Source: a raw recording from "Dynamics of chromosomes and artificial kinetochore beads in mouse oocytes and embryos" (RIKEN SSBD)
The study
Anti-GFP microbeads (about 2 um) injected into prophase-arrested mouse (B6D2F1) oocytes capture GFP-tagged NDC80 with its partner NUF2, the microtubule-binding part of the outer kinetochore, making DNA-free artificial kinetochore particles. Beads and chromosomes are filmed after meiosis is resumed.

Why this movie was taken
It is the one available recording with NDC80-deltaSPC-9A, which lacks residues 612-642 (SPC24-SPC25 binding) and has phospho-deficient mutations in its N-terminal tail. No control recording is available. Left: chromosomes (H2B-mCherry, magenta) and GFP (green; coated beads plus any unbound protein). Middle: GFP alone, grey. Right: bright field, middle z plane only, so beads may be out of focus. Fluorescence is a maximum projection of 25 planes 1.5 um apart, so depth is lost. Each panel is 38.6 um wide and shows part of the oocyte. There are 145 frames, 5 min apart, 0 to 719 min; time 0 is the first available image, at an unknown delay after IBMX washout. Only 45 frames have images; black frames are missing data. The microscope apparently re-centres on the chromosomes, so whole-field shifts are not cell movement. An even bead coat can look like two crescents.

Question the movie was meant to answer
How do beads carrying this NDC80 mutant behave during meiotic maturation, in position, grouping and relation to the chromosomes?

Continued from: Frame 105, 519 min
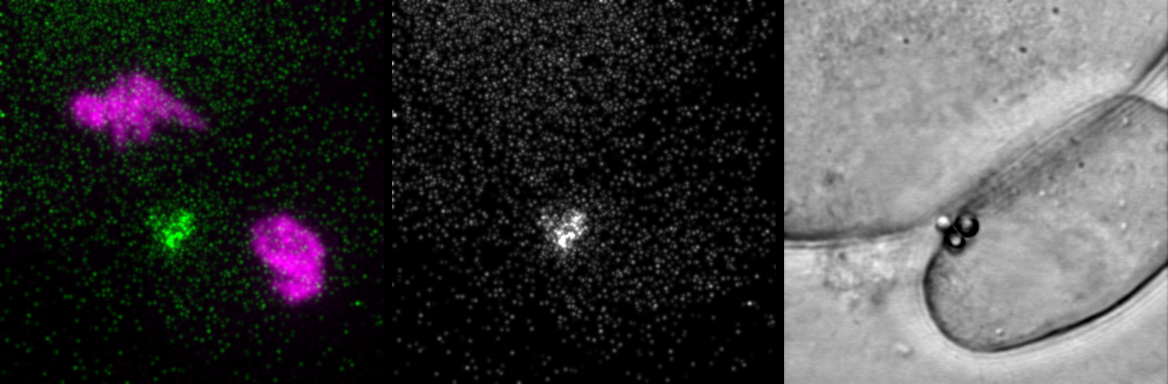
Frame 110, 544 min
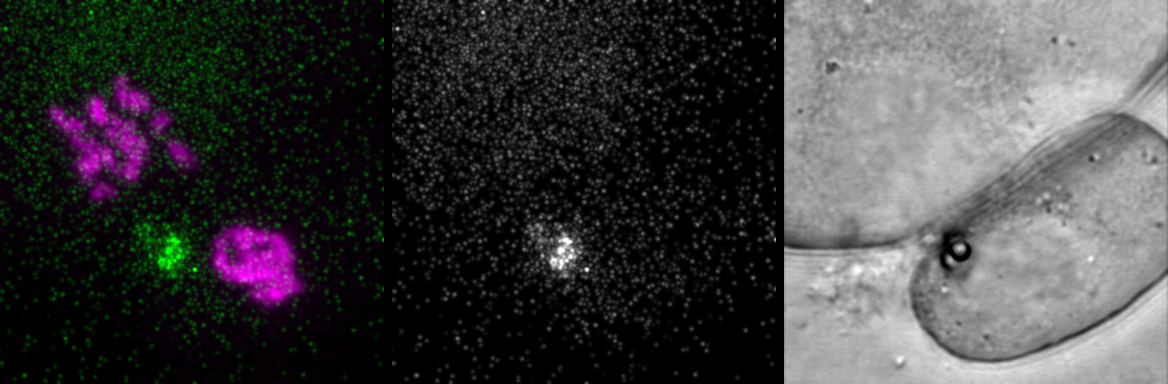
The oocyte has entered a prometaphase-like stage of meiosis II. Its compact chromosome set has opened into many distinct bodies, probably sister-chromatid pairs, scattered over about 14 by 12 µm. Two lie apart on the polar-body side, where the tapering arm was, supporting the idea that the arm was displaced chromosomes rather than tilt alone. A new microtubule array is probably spreading them, but no plate or spindle axis is evident.

The polar-body set stays together but loosens, with dark gaps inside a rounded, ring-like outline. This may be chromosome rearrangement, early decondensation or a changed viewing angle.

The beads remain grouped, with a bright part and a dimmer part nearer the junction. An in-focus bead now lies inside the polar body's corner, strengthening the case for inheritance. The polar-body chromosomes have come from 12 to about 9 µm from the beads, mostly by their own movement; the oocyte set remains about 12 µm away. Nothing shows NDC80-NUF2 engaging either set's microtubules.

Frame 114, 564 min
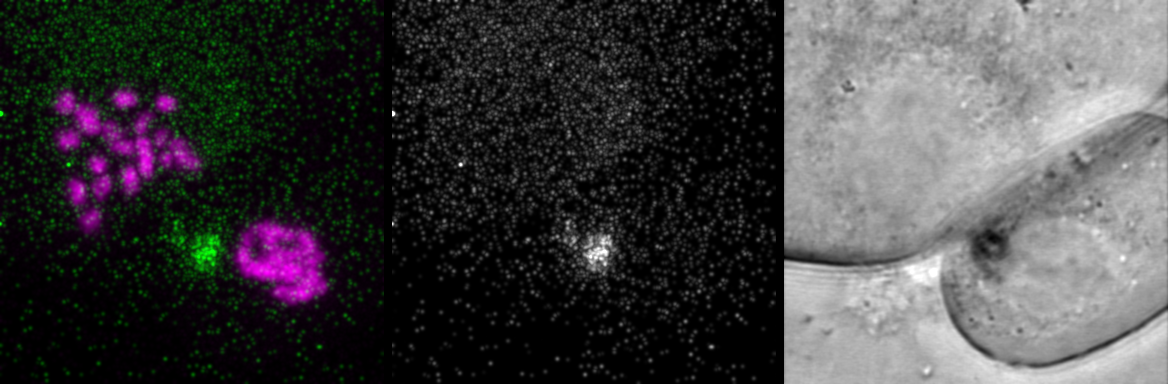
The oocyte is deepening its meiosis II prometaphase. Its chromosomes, probably sister-chromatid pairs, spread from about 14 by 12 to 14.5 by 14 µm, with wider gaps between many bodies. The two chromosomes left apart on the polar-body side rejoin the array by 554 min as the tip of a roughly triangular outline, so they were not lost. A microtubule array is probably moving chromosomes individually, and the organelle-poor zone around them fits that, but no plate or clear bipolar axis is visible.

The polar-body set keeps its rounded outline and the same dark gaps. That makes ongoing rearrangement less likely, but its chromatin state remains uncertain.

The beads stay grouped as bright and dim parts and move about 3 µm with the polar body's rounded end, supporting inheritance. They shift focus, end about 8 µm from the polar-body chromosomes, and remain 12–13 µm from the oocyte set. Polar-body movement explains most of this; NDC80-NUF2 need not be pulling.

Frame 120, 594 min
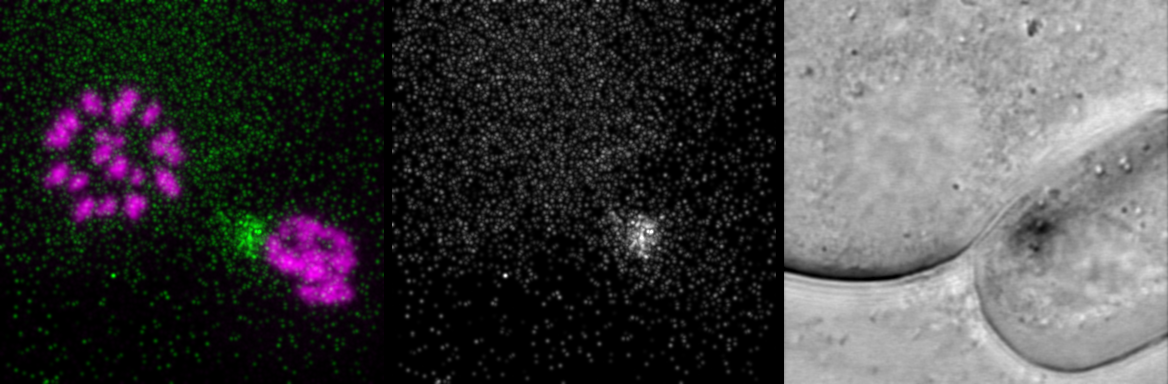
The oocyte is reorganising its meiosis II chromosomes. The triangular scatter breaks up by 574 min, and by 594 min they form a rounded array about 14 by 13 µm, with evenly spaced bodies around the outside and several within. Microtubules have probably re-sorted them, either over an early spindle or into a plate now seen end-on, perhaps after the spindle turned. Projection cannot separate these, and the spindle is unlabelled.

The polar body slides 3–4 µm along the oocyte surface, mostly after 574 min, carrying its chromosomes and the beads. Its chromatin keeps the same gaps and side lobe, so little rearrangement is visible there.

The beads move slightly farther than the polar body's end. They come from 7.5 to 6.5 µm from the centre of its chromosomes, and their bright part now meets the chromatin edge. Confinement could explain this small approach; residual microtubules gripping NDC80-NUF2 remain possible, and contact is unproven. Their distance from the oocyte set grows to about 16 µm, so nothing suggests recruitment to the meiosis II spindle.

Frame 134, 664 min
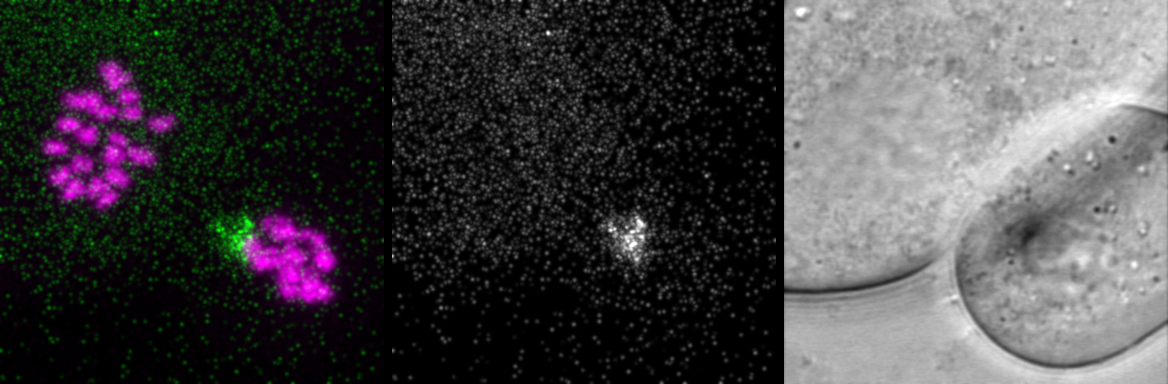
The oocyte is reorienting its meiosis II chromosomes. At 604–614 min they still form a rounded rosette, with most long axes pointing outward from its centre, as expected for a plate or early spindle seen end-on. By 654 min the array has become irregular, roughly 15 by 13 µm, with one body jutting from an end and another toward the polar body. By 664 min the outward pattern has gone, and many bodies lie roughly parallel to one another, across the array's longer axis. A bipolar spindle tipping from end-on toward side-on would produce this change, although microtubules re-sorting chromosomes individually could too. No edge-on plate is visible.

The polar-body set also rearranges: its outline opens and lengthens slightly, and distinct lumps remain. That argues against complete decondensation, without showing a spindle.

The beads stay grouped inside the polar-body corner as its membrane rounds away from the oocyte, making inheritance very likely. They come from about 6.5 to 5.5–6 µm from its chromosomes, and their bright part now overlaps the chromatin edge. Residual microtubules gripping NDC80-NUF2 or simple crowding could explain this; projection cannot prove contact. They remain about 17 µm from the oocyte chromosomes.

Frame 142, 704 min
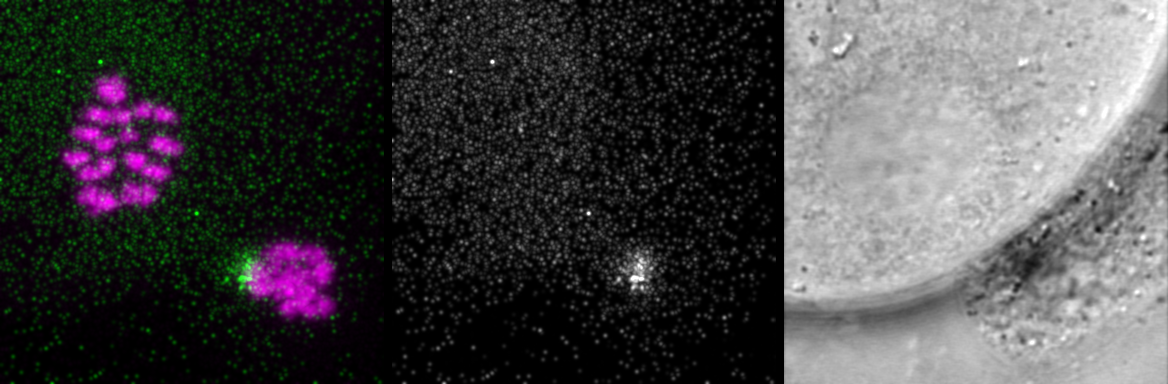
The polar body may be degenerating while the oocyte carries on with meiosis II; polar bodies are thought to be fated for apoptosis (PMC3179692). Its smooth, rounded membrane at 664 min has become a ragged, granular outline. Its chromosomes, distinct lumps before, have blurred into a smoother mass about 9 by 8 µm, while the oocyte's stay crisp. The oocyte border has blurred as well, so a changed focal plane could roughen the bright-field outline; it would not so easily smooth chromatin in a projection through depth, although turning of the set could overlap its lumps.

The beads stay against that chromatin, about 5 µm from its centre, but look dimmer and smaller, about 3 µm across. They may overlap in depth, leave the imaged volume or lose GFP-NDC80; nothing here requires active microtubule gripping. They lie about 17 µm from the oocyte set, beyond the oocyte border, so inheritance by the polar body is now nearly certain.

The oocyte chromosomes gather into a tidier array, about 14 by 12 µm, with the jutting side body drawn in. Many keep the roughly parallel long axes of 664 min, as bivalents did in meiosis I at 250 min, suggesting that a bipolar spindle is pulling sister kinetochores apart. No edge-on plate is visible.

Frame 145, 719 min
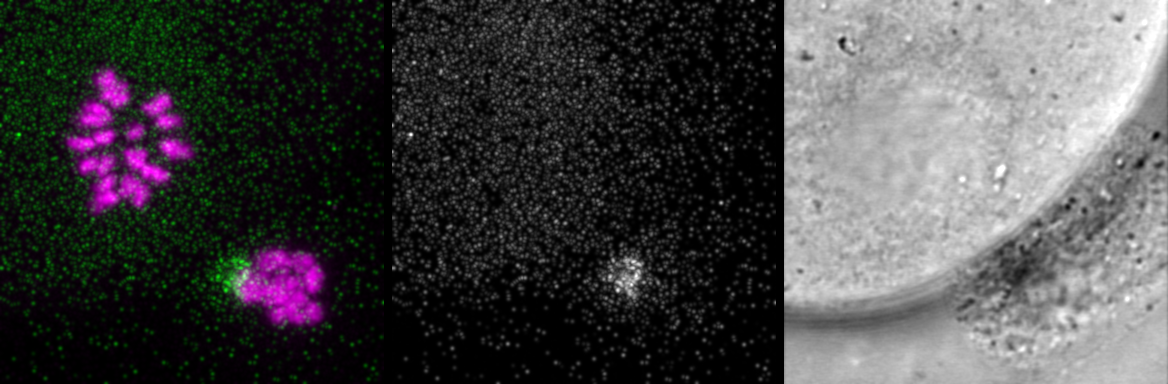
The oocyte ends the movie still in meiosis II, with chromosomes condensed and no anaphase; an unfertilised mouse egg is expected to arrest in metaphase II (PMC8448345). Its array stays about 14 by 12 µm. Gaps open inside it, but the chromosomes' long axes remain mostly parallel, without a clear outward pattern, so bipolar pulling still fits. The broad outline means this could be a tilted plate or continuing prometaphase rearrangement.

The polar body stays ragged and granular, and its chromatin remains as smooth as at 704 min, although a few lumps can be made out. Persistence over 15 min makes a passing blur less likely and is consistent with degeneration, but proves neither that nor decondensation.

The beads remain beside that chromatin, 4–5 µm from its centre and 17 µm from the oocyte set. Their signal becomes a more even haze without losing total brightness since 704 min, which suits defocus better than further loss of GFP-NDC80.

Overall, these beads separated, reached the meiosis I equator, stayed behind in anaphase, and then clumped and were almost certainly inherited by the polar body. Without a control, none of this can be assigned to 9A or SPC24-SPC25 loss.

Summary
CDK1 drives a mouse oocyte out of prophase arrest. Microtubules then sort its chromosomes through NDC80-containing kinetochores, and APC/C starts anaphase. The spindle is unlabelled here, so microtubule action is inferred.

The nucleus was intact at 0 min and broke down between 5 and 35 min. Condensed chromosomes, probably bivalents, spread into a ring by 95 min. They appeared as an oblique belt at 210 min, showed parallel stretching by 250 min and formed a metaphase-like plate by 330 min. The NDC80-NUF2 beads began as one clump, moved to the chromatin, began separating between 70 and 95 min and joined the plate by 300 min.

The chromosomes were parting by 429 min and lay at least 20 µm apart by 439 min, with the beads left between them. The furrow reached the beads at 444 min. They clustered by 459 min and almost certainly went with the polar body. The oocyte's chromosomes reopened into a meiosis II array by 544 min, formed a rosette by 594 min, lay roughly parallel by 664 min and showed no second anaphase by 719 min.

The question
The movie answers this partly. It shows the mutant beads' behaviour well:

- Position: they moved from outside the nucleus (0 min) to one side of the bivalents (180 min), the equator (300–419 min), the division plane (439–444 min) and the polar body (544–719 min).
- Grouping: they clumped, separated, formed a changing row, then clumped again.
- Relation to chromosomes: overlaps were temporary in prometaphase. The beads congressed slightly later than most bivalents, and neither set carried them away in anaphase.

DNA and centromeres on the particle were therefore not needed to reach the equator. Microtubule attachment was not shown, and without a control no effect of 9A or SPC24-SPC25 loss can be identified.

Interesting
1. Late alignment. Two beads lay poleward at 265 min and a pair still sat just off the plate at 290 min, yet all visible beads were within it by 300 min. Balanced pulling or transport by bundles or bivalents could explain this. I am confident of the arrival, not the mechanism. Test: label microtubules, sever them on one side of a bead with a laser, and compare uncoated, wild-type and microtubule-binding-dead beads.

2. Anaphase despite unpaired particles. The beads did not prevent anaphase I. They may create little checkpoint signal or be satisfied by attachment; one oocyte cannot exclude a delay. Test: image MAD1 or MAD2 on beads, and time anaphase with and without them.

3. Approach to polar-body chromatin. The beads came from about 12 µm (519 min) to 4–5 µm (719 min). The approach is clear in projection, but residual microtubules, crowding and polar-body degeneration are all plausible causes. Test: label microtubules, membrane and a viability marker, add nocodazole after extrusion, and track bare beads in three dimensions.

